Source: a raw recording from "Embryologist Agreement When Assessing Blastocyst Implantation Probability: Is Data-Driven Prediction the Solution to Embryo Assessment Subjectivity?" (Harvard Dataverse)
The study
The deposit holds 143 time-lapse recordings, each of one human IVF embryo. Its spreadsheets show that embryologists and a model graded the videos for implantation probability, and that three embryologists gave Gardner scores. There are no treatment or control groups. This embryo's grades and outcome are not given.

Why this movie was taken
It is one of the recordings collected for grading, not chosen for a particular event. A single living embryo lies in a round culture microwell of a time-lapse incubator (EmbryoScope-type, inferred); the large ring is the well wall. Grey is label-free transmitted light at one focal plane, so out-of-focus parts may be missed. 471 frames, about 15.1 min apart (slightly uneven), run from 0.7 to 118.7 h on the instrument's clock (zero inferred to be insemination); frame 100 = 25.6 h, 200 = 50.7 h, 300 = 75.8 h, 400 = 101.1 h. No stimulus is recorded; insemination method, culture conditions and pixel size are unknown. The well is empty in frames 93-95 (inferred: embryo taken out and put back). Made from compressed video, shrunk to 360 px, labels blanked, fixed contrast, no registration; abrupt whole-field changes are probably from the instrument or dish handling.

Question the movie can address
How does this embryo's appearance change over about five days in culture, and when?

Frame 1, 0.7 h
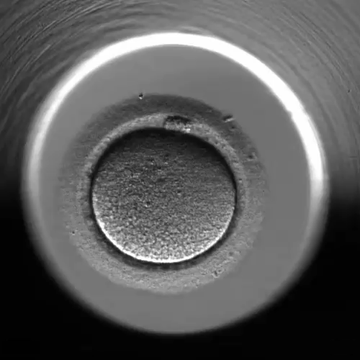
The system is a human egg at the very start of development, a single large cell that carries nearly all the RNA, protein and mitochondria its first divisions will use. Around it lies the zona pellucida, a thick glycoprotein coat that binds sperm and later holds the blastomeres together. In the narrow perivitelline space between coat and cell sits one small granular body, most likely the first polar body. Its presence indicates that the oocyte has finished meiosis I and probably reached metaphase II. The cumulus cells are already gone at 0.7 h, which fits ICSI, because eggs inseminated conventionally usually keep their cumulus until the next day, but the method is not recorded.

In human eggs generally, sperm PLCζ triggers calcium oscillations that release the metaphase II arrest. A second polar body follows within a few hours, then two pronuclei, cleavage, genome activation around the 4- to 8-cell stage, compaction and a blastocyst by about day 5. The recording tests when this embryo passes these steps.

For now the cytoplasm is evenly granular and the cell outline smooth, with no pronuclei, second polar body or furrow visible in this plane. The egg therefore looks pre-pronuclear, and this frame alone cannot show whether it has been activated.

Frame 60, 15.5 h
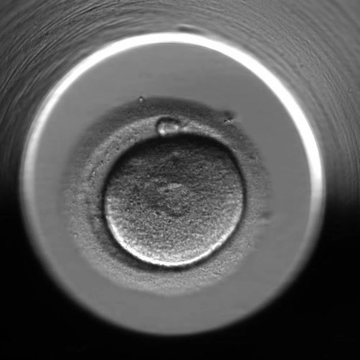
The egg has been activated and is now a zygote: it has left metaphase II arrest and rebuilt interphase nuclei. Faint clearings appear in the granular cytoplasm at about 7–8 h, and by 9.5–10.5 h two rounded pronuclear outlines lie side by side near the cell centre. By 12.5–14 h they overlap, and they stay together to 15.5 h. Two outlines make normal two-pronuclear fertilization likely, although one plane could miss a third.

In human zygotes generally, falling CDK1 activity lets envelopes form around the chromatin, nuclear import swells the pronuclei, and a sperm-derived microtubule aster with dynein draws them together, which fits the closing gap here. DNA replication is probably under way.

Between 0.7 and 3.2 h the cell drew back from the zona near the polar body, and a smooth, refractile body appeared there. The timing fits second polar body release, though reshaping of the first is possible, and focus also settled over these hours. The perivitelline space stays wider, and no furrow has formed.

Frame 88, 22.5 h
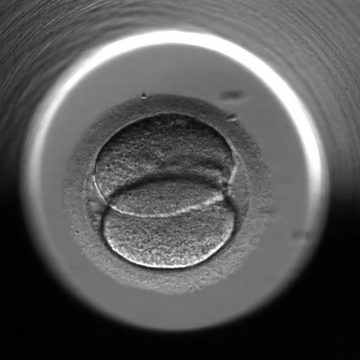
The zygote has completed its first mitosis and is now a two-cell embryo. By 19.0 h two adjoining pronuclear outlines are clearer near the cell centre, with small bright spots probably marking nucleolar precursor bodies. This strengthens the reading of two-pronuclear fertilization, although a single plane could still miss another pronucleus. Both outlines vanish between 19.5 and 19.8 h: rising CDK1 activity probably dismantled the envelopes, letting spindle microtubules reach the parental chromosomes. The cell rounds up, fitting mitotic cortical tension, and stays undivided to 21.8 h. At 22.0 h it elongates toward the polar body and gains a waist, and by 22.3 h two cells are separated, so cytokinesis takes about 15–30 minutes.

An actomyosin ring normally drives such a furrow, with new membrane added as it deepens. The two large blastomeres overlap in projection, so their relative volumes are uncertain; folds and a small tented edge near the junction suggest recent division. The elongating cell presses the polar body material flat against the zona, where it soon becomes indistinct. If zero is insemination, this division is early: embryos that became transferable blastocysts in one clinic lost their pronuclei at 24.8 ± 2.6 h and divided at 27.2 ± 3.6 h [PMC4074839]. The interval of about 2.5 h between the two events is ordinary.

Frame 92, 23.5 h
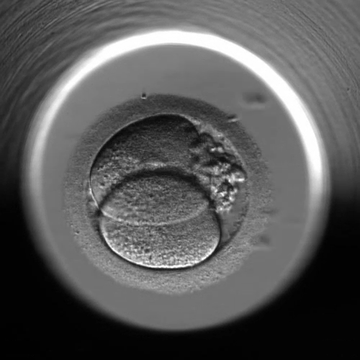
The two-cell embryo is now fragmenting: the surface beside its new cleavage junction is breaking into blebs. A small protrusion appears by 22.8 h at the tented edge noted earlier and becomes a cluster by 23.0 h. The cluster then spreads along the adjacent blastomere's flank, filling much of the perivitelline space on that side by 23.5 h. That blastomere draws back from the zona as its flank turns knobbly, while its sister stays smooth, so it is probably the main source.

Blebs typically form where actomyosin pressure pushes membrane off a weakened cortex. Incomplete settling of the cortex after cytokinesis probably explains this site and speed. Polar body remnants may contribute, but the mass looks too extensive to be only those. Local lysis is less likely, since both main cell outlines persist.

Whether the blebs have pinched off is unclear; in other human embryos, some are later reabsorbed. Enclosed fragments would take cytoplasm from the blastomere, and whether they contain DNA cannot be seen.

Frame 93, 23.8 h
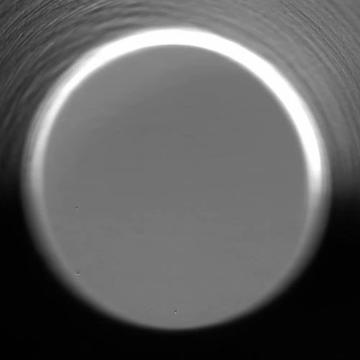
The two-cell embryo is out of the well at 23.8 h, so this frame tells us nothing about its physiology. Zona, both blastomeres and fragments all vanished within one 15-min interval. Lysis cannot explain that, because a dying embryo would leave its zona and debris behind, so it was almost certainly lifted out, for a reason not recorded.

Its development presumably continues unseen. Blastomeres this soon after division are probably in early interphase, with the cortex still settling and blebs either being reabsorbed or pinching off. Handling could briefly change temperature or pH, which in other work can disturb microtubules and metabolism, but no such effect is shown here. Pipetting may also turn the embryo or shift loose fragments, so a different arrangement on its return would not by itself show that fragmentation had advanced or reversed.

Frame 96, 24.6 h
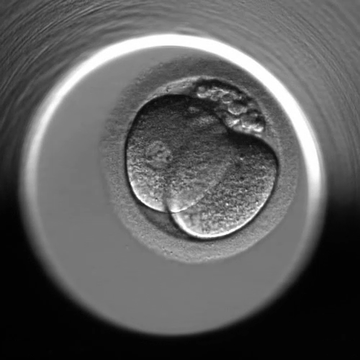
The two-cell embryo is back and in interphase: one blastomere has rebuilt its nucleus, a rounded clearing with several small dark spots, probably nucleolar precursor bodies. This appears within about two hours of division and supports the earlier guess of early interphase. DNA replication may be under way. The sister's nucleus is not visible, most likely because it lies outside this plane. Two blastomeres and a matching load of fragments make it very likely the same embryo.

Both blastomeres now have smooth, taut outlines, so the cortex has probably regained even actomyosin tension since the knobbly stage at 23.5 h. The fragments sit as a compact cluster of separately outlined, rounded bodies between the cells and zona, beside the cleft. Many have probably pinched off, though thin connections could be missed. Turning during handling could also have hidden a rough flank, so neither the source cell nor any net reabsorption can be judged. No handling damage is evident: the zona and both cells look intact.

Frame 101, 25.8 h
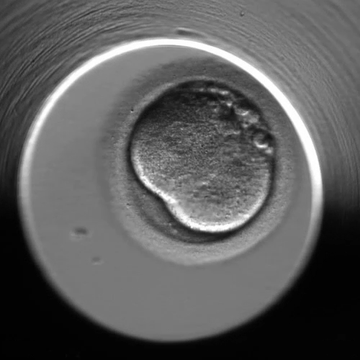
The two blastomeres appear to settle closer together, as sister cells often do early in interphase once mitotic tension eases and cadherin-based adhesion can pull their membranes together, but spreading is not proven here. The cleft beside the fragments steadily closes over about an hour, and the opposite cleft becomes a shallow notch, leaving a nearly continuous outline. The focal plane moves over the same hour, as the sharpening well wall shows, and a freshly replaced embryo may also roll, so part or all of the change could be a different view of the same two cells. The fragments lie in a thinner layer against the zona. Some may be reabsorbed or hidden by the cells, but no fragment is clearly seen merging.

The boundary between the cells also fades, so reversal of cleavage by fusion is possible, though overlap or defocus is likelier. The visible nucleus persists to 25.3 h, its dark spots turning bright, is faint at 25.6 h and is lost by 25.8 h. That contrast reversal also fits defocus. Nuclear envelope breakdown would be very early, about three hours after division, and neither cell rounds up.

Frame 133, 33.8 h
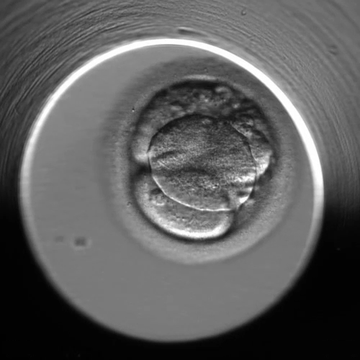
The embryo has begun its second round of cleavage, after remaining two-celled until 33.3 h. The boundary between the sisters returns by 26.6–27.1 h and sharpens, ruling against the fusion considered earlier. A rounded clearing is again discernible in the same blastomere by 26.6–27.6 h, so the nucleus lost from view at 25.8 h was most likely out of focus rather than broken down; the long wait before division agrees.

Between 28.6 and 32.6 h, the fragments beside the junction settle into separate rounded bodies, some fairly large. They persist rather than being visibly reabsorbed, so they probably hold cytoplasm lost to the blastomeres; coalescence or a focus change could explain their larger appearance.

From 31.6 h the sisters bulge apart at a deeper notch, perhaps as cortical tension rises toward mitosis, and at 33.3 h the lower one rounds up further. The packing then changes abruptly: by 33.6–33.8 h a round cell overlies two peripheral lobes separated by a new cleft, suggesting at least three cells. About 11 h after first cleavage, this timing is typical; 10.4 ± 4.5 h was reported for embryos that became good blastocysts [PMC4074839]. Overlap and debris prevent a secure count, and rotation contributes to the new arrangement.

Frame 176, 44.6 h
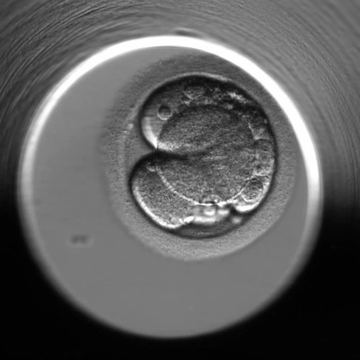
The embryo has completed its second cleavage and is most likely four-celled. By 34.1–34.3 h the dark junctions seen through the overlying round blastomere meet in a three-way pattern, fitting one cell resting on three others, so both sisters divided within about an hour. Such near-tetrahedral packing usually arises when they divide along different axes.

One blastomere then begins to constrict and recovers. The lower peripheral cell is indented at 35.8 h, looks like two lobes at 36.1–36.9 h, and by 37.1 h is a single smooth cell with no boundary inside. Only two to three hours after its birth, another mitosis is unlikely, so this is probably a passing cortical contraction. Failed cytokinesis is the alternative: with blastomere fusion it is classed as reverse cleavage, seen in about a quarter of blastocysts in one time-lapse series [PMC9356443]. Without visible nuclei the two cannot be separated.

Afterward the arrangement holds to 42.9 h, and the cells are probably in the third cycle. In human embryos generally, maternal RNAs are being degraded and major genome activation approaches at this stage; neither can be seen here.

Fragments persist around the margin, so large-scale reabsorption remains unsupported. By 44.6 h the lower blastomere has drawn back, exposing fragments beside it. Reshaping before division is possible, though focus is also shifting; a fifth cell is not established.

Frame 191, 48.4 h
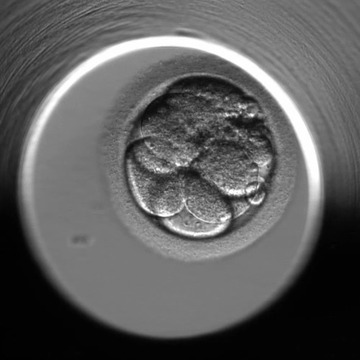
The embryo has passed through its third cleavage round and probably now has about seven or eight cells, though overlap and fragments prevent a firm count. The lower peripheral blastomere divides first: by 44.9–45.1 h an upright cell and a second, paler cell deeper in the embryo lie in its place. New clefts radiate from the centre by 45.4 h, the upper margin becomes notched by 45.9 h, and more boundaries appear by 46.4 h. The blastomeres therefore divide nearly together within about two hours, roughly 11–12 h after the previous round. The reshaping at 44.6 h was therefore most likely the start of this round.

From 47.1 h the lower cells hold their arrangement while the upper notch fills in and neighbouring outlines merge. The daughters are probably relaxing and adhering after cytokinesis; this is too limited and too early to call compaction. The upper flank is ragged, from old fragments pushed together or fresh blebbing, and some rounded bodies persist at the margin. In human embryos generally, major genome activation occurs around this stage, and continued development will depend on it.

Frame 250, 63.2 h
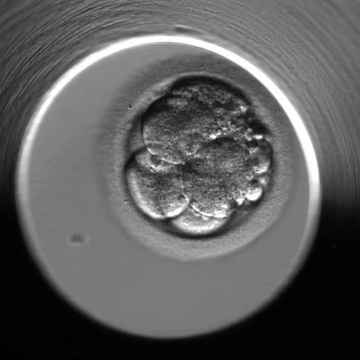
The embryo has paused in cleavage: its blastomeres rearrange by about 50 h, then hold much the same packing for about 13 h with no clear new furrow. A long interphase around the 8-cell stage is common in human embryos, when they depend increasingly on newly activated genes, but a delay or arrest would look the same here.

Between 49.7 and 50.2 h, the two cell outlines beside the lower junction give way to one large, rounded profile, and the boundary between them does not return. Most of the focus change came about an hour earlier, so defocus alone is a poor explanation. Reversed cleavage, in which sister cells fuse, fits the speed; reverse cleavage is common in human embryos [PMC9356443]. One cell rolling over the other fits as well, and nuclei would be needed to decide. The earlier count of seven or eight now looks less secure, because only about five or six large profiles are distinct.

Deep notches persist between blastomeres, so adhesion has not drawn them into a compacted mass. Rounded fragments become more distinct along the flank by 63.2 h, through fresh shedding or redistribution, and the upper side stays ragged. Cytoplasm therefore probably remains lost to the blastomeres.

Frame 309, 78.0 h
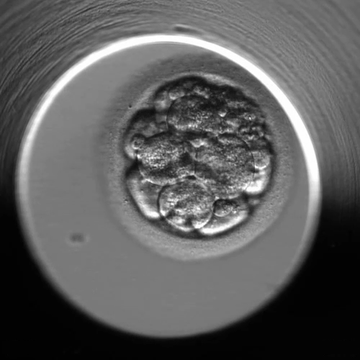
The embryo has resumed cleavage, so the long pause was not an arrest of the whole embryo. After little change to 65.5 h, the lower left blastomere stretches at 65.7 h and divides by 66.0–66.2 h into a rounded cell and a paler peripheral one, with small bodies left at the new cleft. The rounded daughter then lies across the two lower peripheral cells by 68.2 h. At 70.0–70.2 h the large upper blastomere gives way to two smaller profiles separated by a cleft, most likely its daughters. These divisions are staggered over about four hours, unlike the nearly synchronous third round, and probably belong to the fourth. Perhaps nine to twelve cells are present, but overlap prevents a firm count. Continued division suggests the embryo's own genome is now supporting the cycle, though transcription cannot be seen.

From 73.0 to 78.0 h the packing holds. Cells stay rounded with distinct boundaries, so cadherin adhesion and cortical tension have not yet compacted them; this is not clearly late for a human embryo, since full compaction started at about 80 h on average in one series [PMC9883889]. Small round bodies appear beside the lower cell by 69.5 h and the left cell by 75.5 h, probably fresh or displaced fragments.

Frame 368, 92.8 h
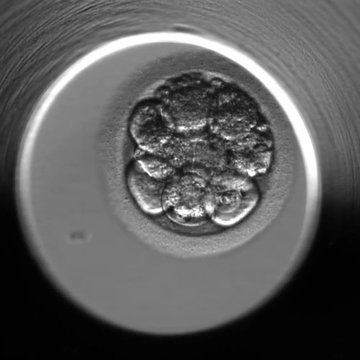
The embryo stays largely uncompacted through this interval. Until about 88 h its central blastomeres remain separate, rounded cells. Between 89 and 92.8 h, the large central cell loses its sharp circular outline and the middle cells look like a flatter band with faint boundaries, but the well wall loses sharpness over the same hours. The plane has therefore moved, and the blurring cannot be read as adhesion. In human embryos, rising actomyosin tension at the outer cortex, together with E-cadherin adhesion, normally draws cells together around day 4; embryos that later compact fully start at about 80 h on average, and those that exclude cells at about 88 h [PMC9883889], so this embryo is somewhat slow.

The lower cells draw back from the zona from about 90 h, leaving a wider gap beneath them, which could be an early contraction of the whole mass. Yet the lower round cell and its two neighbours keep sharp outlines and deep notches. The left side gains extra boundaries by 87.8 h, probably from division, but no count is secure.

The small body beside the lower right cell becomes a rounded, ringed structure over it between 85.6 and 88.8 h: a fragment, perhaps engulfed, or a vacuole. No cavity is evident.

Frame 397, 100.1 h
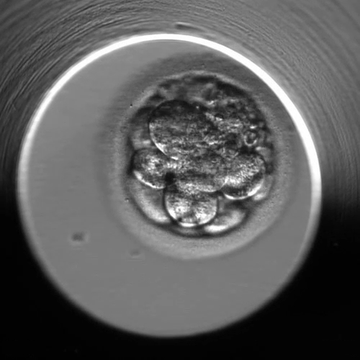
At least one blastomere divides in this interval, so the embryo is still cleaving at about 98 h rather than settling into a compact morula. Packing changes little to 95.4 h. By 96.9–97.6 h a large cell right of centre has a sharp, circular outline, fitting mitotic rounding. At 97.9 h it is cut by notches on opposite sides, a furrow caught in progress, and small rounded bodies appear along the new cleft by 98.1–98.4 h, probably cytoplasm shed during cytokinesis as at the first cleavage. By 98.9 h two smaller round cells lie side by side, and by 100.1 h the inner one has spread into a flatter profile against its neighbours, probably through renewed cadherin adhesion as cortical tension falls.

The focal plane jumps at 96.1 h (the well wall sharpens too), so cells newly visible there are not necessarily new. Such distinct, rounded cells show that the embryo is not compacted at this stage.

The large upper cell now merges with inner neighbours, perhaps an early attempt at compaction, while the lower round cell, the two peripheral cells beside it and the fragments remain outside. No cavity is visible; in transferred blastocysts of one clinic fluid first appeared at 100 ± 7 h [PMC4074839], so this embryo is slow but within reach of that range.

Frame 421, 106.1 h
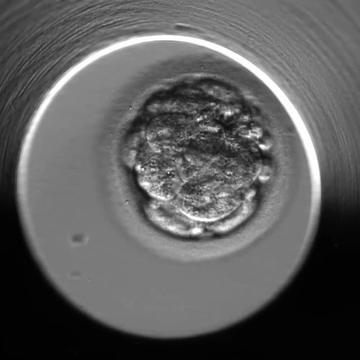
The embryo is now compacting, after one more division. The lower round cell shows an internal cleft at 100.4 h, and by 100.9 h a clearly smaller round cell is left in its place, about three-quarters of the former diameter, as expected if it has halved in volume. This cell is then incorporated: it broadens against its neighbours by 102.1 h, and the deep notches beside it fill in by 104.1 h, giving the central mass a smooth, nearly continuous outline. Rising cortical actomyosin tension and E-cadherin adhesion probably drive this spreading, as in other mammalian embryos. It holds to 106.1 h with the focus steady, so defocus is an unlikely explanation.

The large upper cell gives way to a smaller rounded profile by 103.1 h and two adjacent profiles by 104.1 h, probably through division, though rearrangement is possible. These cells then flatten into the mass. Fine boundaries inside it at 106.1 h show that the cells adhere rather than fuse.

The two pale crescents left outside are whole cells: they are the two lower peripheral blastomeres, followed in place since the fourth round and now stretched along the zona, partly out of focus. Smaller fragments also stay outside. Outer-cell polarity and tight junctions, needed for cavitation, cannot be seen, and no cavity is secure. Compaction is late for a human embryo, since even embryos that excluded cells began at about 88 h in one series [PMC9883889].

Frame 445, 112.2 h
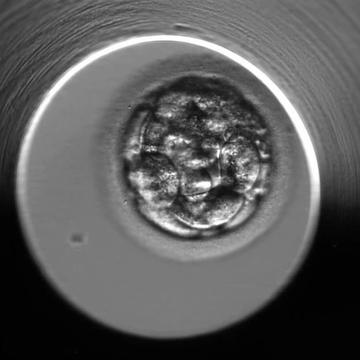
The embryo has probably begun to collect fluid between its cells, while part of the compacted mass loosens and a cell divides. The upper left cell bulges and sharpens by 107.2–108.2 h. A small high-contrast gap opens between the right and lower cells at 107.7–108 h and widens to 109.2 h, but it has nearly closed by 109.9 h, so this first space is transient. Between 109.9 and 110.2 h the large rounded cell on the right gives way to two cells side by side, most likely its daughters, and new clear gaps appear around them. By 110.7 h the daughters press together along a straight boundary. By 112.2 h smooth-edged clear spaces separate the central cells from the right one, and the lower crescent-shaped cells thin against the zona, fitting pressure from within.

In mammalian embryos generally, outer cells sealed by tight junctions pump in sodium through Na⁺/K⁺-ATPase, and water follows; small pockets open between contacts and later merge into one blastocoel. Neither seal nor pump is visible here.

Some gaps may instead be clefts left by division and partial decompaction, which is common: about 60% of human morulae loosened and compacted again in one series, sometimes around a division [PMC9883889]. Some pockets could be vacuoles inside cells. No single cavity or inner cell mass is identifiable yet.

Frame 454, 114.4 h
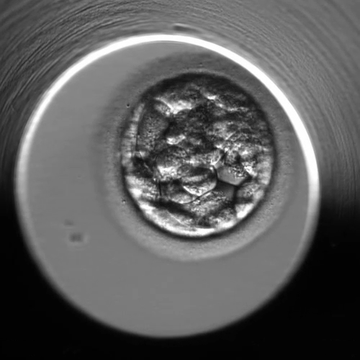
The embryo's outer cells are spreading into a continuous layer, probably the start of trophectoderm, as fluid pressure builds inside. The two lower crescent-shaped cells thin first, and by 113.4 h their separate outlines are gone into a smooth rim, so they have most likely joined the outer layer. The left and right cells keep rounded outlines until about 113 h, then flatten into their neighbours by 113.7 h. The mass widens by a few percent between 112.2 and 114.4 h, fills most of the remaining space beneath the zona, and its ragged margin becomes smoother. This outward spreading favours cavitation over simple decompaction, though no clear zona thinning shows yet.

In the lower right, the gap between rounded cells gives way at 113.7–114.4 h to straight boundaries meeting at angles around a smooth, clear patch. Such angles fit epithelial cells pulling on shared junctions, where tight junctions would help hold fluid, but neither junctions nor pumping can be seen. The patch could be a fluid pocket or the face of a thin, stretched cell.

Changing overlap or a slow focus drift may contribute. The interior remains crowded, with no single blastocoel or inner cell mass identifiable.

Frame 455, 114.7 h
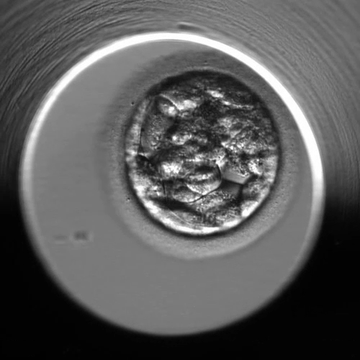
The outer layer holds its new organisation over these 15 minutes: the straight boundaries at the lower right still meet at the same angles, so the cells there are keeping their contacts under tension rather than rounding up again. The mass still fills the zona, with no measurable expansion or zona thinning, so any fluid gain in this interval is too small to see.

The one local change is in the clear patch, which narrows as granular cytoplasm covers its upper part while its lower edges stay in place. If the patch is a fluid pocket, a neighbouring cell has probably spread across it, or fluid has moved elsewhere between the cells; if it is a thin cell face, organelles have shifted within that cell. A slight focus change could do the same, and one interval cannot separate these. The shrinkage gives no support to this patch being a steadily growing blastocoel. No single cavity or inner cell mass is identifiable yet.

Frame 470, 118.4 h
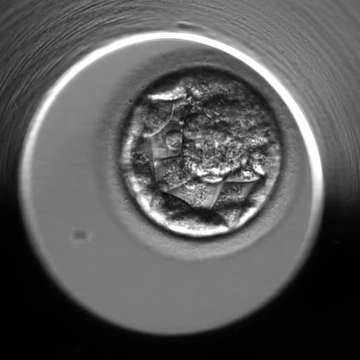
The embryo is now most likely an early blastocyst: fluid is opening a cavity along one side while the outer cells stretch into a thin epithelium. At 115.9 h the whole embryo contracts by about 2% in diameter within 15 minutes, then enlarges steadily by about 5% to 118.4 h. A small loss of fluid or a pulse of cortical contraction followed by refilling would explain this; early blastocysts commonly pulse in this way. The zona's outer edge moves much less than the embryo, so the zona is beginning to thin, supporting net fluid uptake, probably driven by Na⁺/K⁺-ATPase.

The clear patch beside the lower right cells extends as a wedge by 115.9–116.7 h, so its narrowing at 114.7 h was temporary, and a second clear area opens on the left from 116.2 h. By 118.4 h, clear areas crossed by straight, angular boundaries curve around the lower left of a granular mass. These boundaries fit trophectoderm cells pulled taut, seen face-on, probably over a shared blastocoel. The focal plane moves after 117.9 h, so some of these boundaries may have come into view rather than formed then, and one plane cannot prove the pockets connect.

The granular mass may include the inner cell mass, but overlying trophectoderm prevents identification. A small round body persists beside it from 116.7 h, perhaps a trapped fragment, an excluded cell or a nucleus.

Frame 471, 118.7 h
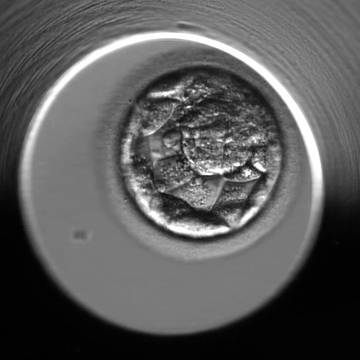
The embryo keeps its early-blastocyst organisation, with no change here that can be assigned to its cells alone. Within 15 minutes the granular mass's left and lower margin, which had been ragged and nearly straight on the left, appears as a smooth convex curve with fine boundaries between cells inside it. The focal plane is still moving at this moment, as the sharpening well wall shows, so the rounder outline may simply be a different level of the same cell group. If the cells really are drawing together, cortical actomyosin tension and cadherin adhesion would be the likely means and a forming inner cell mass a possible result, but I cannot assign its fate.

The taut outer cells around it keep their angular junctions while granules shift within or beneath them, so the epithelium holds. The embryo's diameter changes by less than 1%, too little to read as fluid uptake over this interval. The small round body stays in place, which does not settle its identity.

The record ends with probable cavitation under way but no hatching, and no proof of one continuous blastocoel.

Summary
A fertilized human egg divides without growing, then its cells adhere, form an epithelium and pump fluid into a cavity. This egg was probably pre-pronuclear at 0.7 h, showed two pronuclear outlines by 9.5–10.5 h, lost them between 19.5 and 19.8 h, and divided at 22.0–22.3 h. Blebs beside the new cleft became a fragment cluster within an hour. The second round began at about 33.6 h and probably gave four cells by 34.3 h; the third ran from about 44.9 to 46.4 h. Two changes looked like cleavage in reverse: a blastomere constricted and recovered at 35.8–37.1 h, and two outlines became one at about 50 h. Cleavage then paused until about 66 h and resumed unevenly, with divisions at about 66, 70, 98 and 100.5 h and probably 110 h.

The cells were still separate and rounded at 97 h. Compaction was convincing by 104–106 h, presumably through E-cadherin adhesion and actomyosin tension, and it loosened again around 107–110 h. Fluid spaces probably opened between 108 and 112 h, at first transiently. By 118.4 h taut outer cells, probably trophectoderm, surrounded clear areas and a granular mass. The embryo contracted by about 2% at 115.9 h, then widened by about 5% beneath a thinning zona. Sodium-driven water uptake probably caused the widening, but no pump was imaged.

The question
The movie answers this partly. The large changes in appearance are clear and datable: a single cell (0.7 h), two cells with fragments (22.3–24.6 h), a multicellular embryo with deep notches (63.2 h), a smoother compacted mass with two cells and fragments outside (106.1 h), and angular outer cells around a granular mass, most likely an early blastocyst (118.4–118.7 h). First cleavage is timed best, to within about 15 minutes. Relative to published human averages, first cleavage was early but compaction and cavitation were late.

Later timings are weaker. Overlap and fragments prevent firm cell counts after four cells. Focus shifts near 25, 43–49, 89–96 and 118 h imitate changes in adhesion and shape, and one plane cannot prove a continuous blastocoel or identify the inner cell mass. Implantation potential cannot be judged.

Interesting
1. Fragmentation burst from one flank within an hour of first cytokinesis (22.3–23.5 h), and small bodies again appeared at a new cleft at 98 h. Cortical weakness left by the furrow could explain both; I am confident of the timing, less of the cause. Membrane and myosin imaging in donated research embryos, with DNA staining of fragments, would test this.

2. One blastomere constricted into two lobes and became single again within about an hour (35.8–37.1 h), and two outlines merged at 49.7–50.2 h. Cortical contraction, failed cytokinesis or cell fusion could be responsible. I am confident that the first shape change was real and reversible, and unsure whether the second was fusion or overlap. Nuclear and membrane reporters would show whether a binucleate cell resulted.

3. The crescent-shaped bodies outside the compacted mass at 106.1 h trace back to two lower peripheral blastomeres, and their outlines disappear into the outer rim by 113.4 h. They were probably late joiners that became trophectoderm rather than discarded cells. I am fairly sure of their origin; their fate is a guess. Three-dimensional membrane and nuclear imaging could follow them, with ploidy testing to show whether late-joining cells are abnormal.

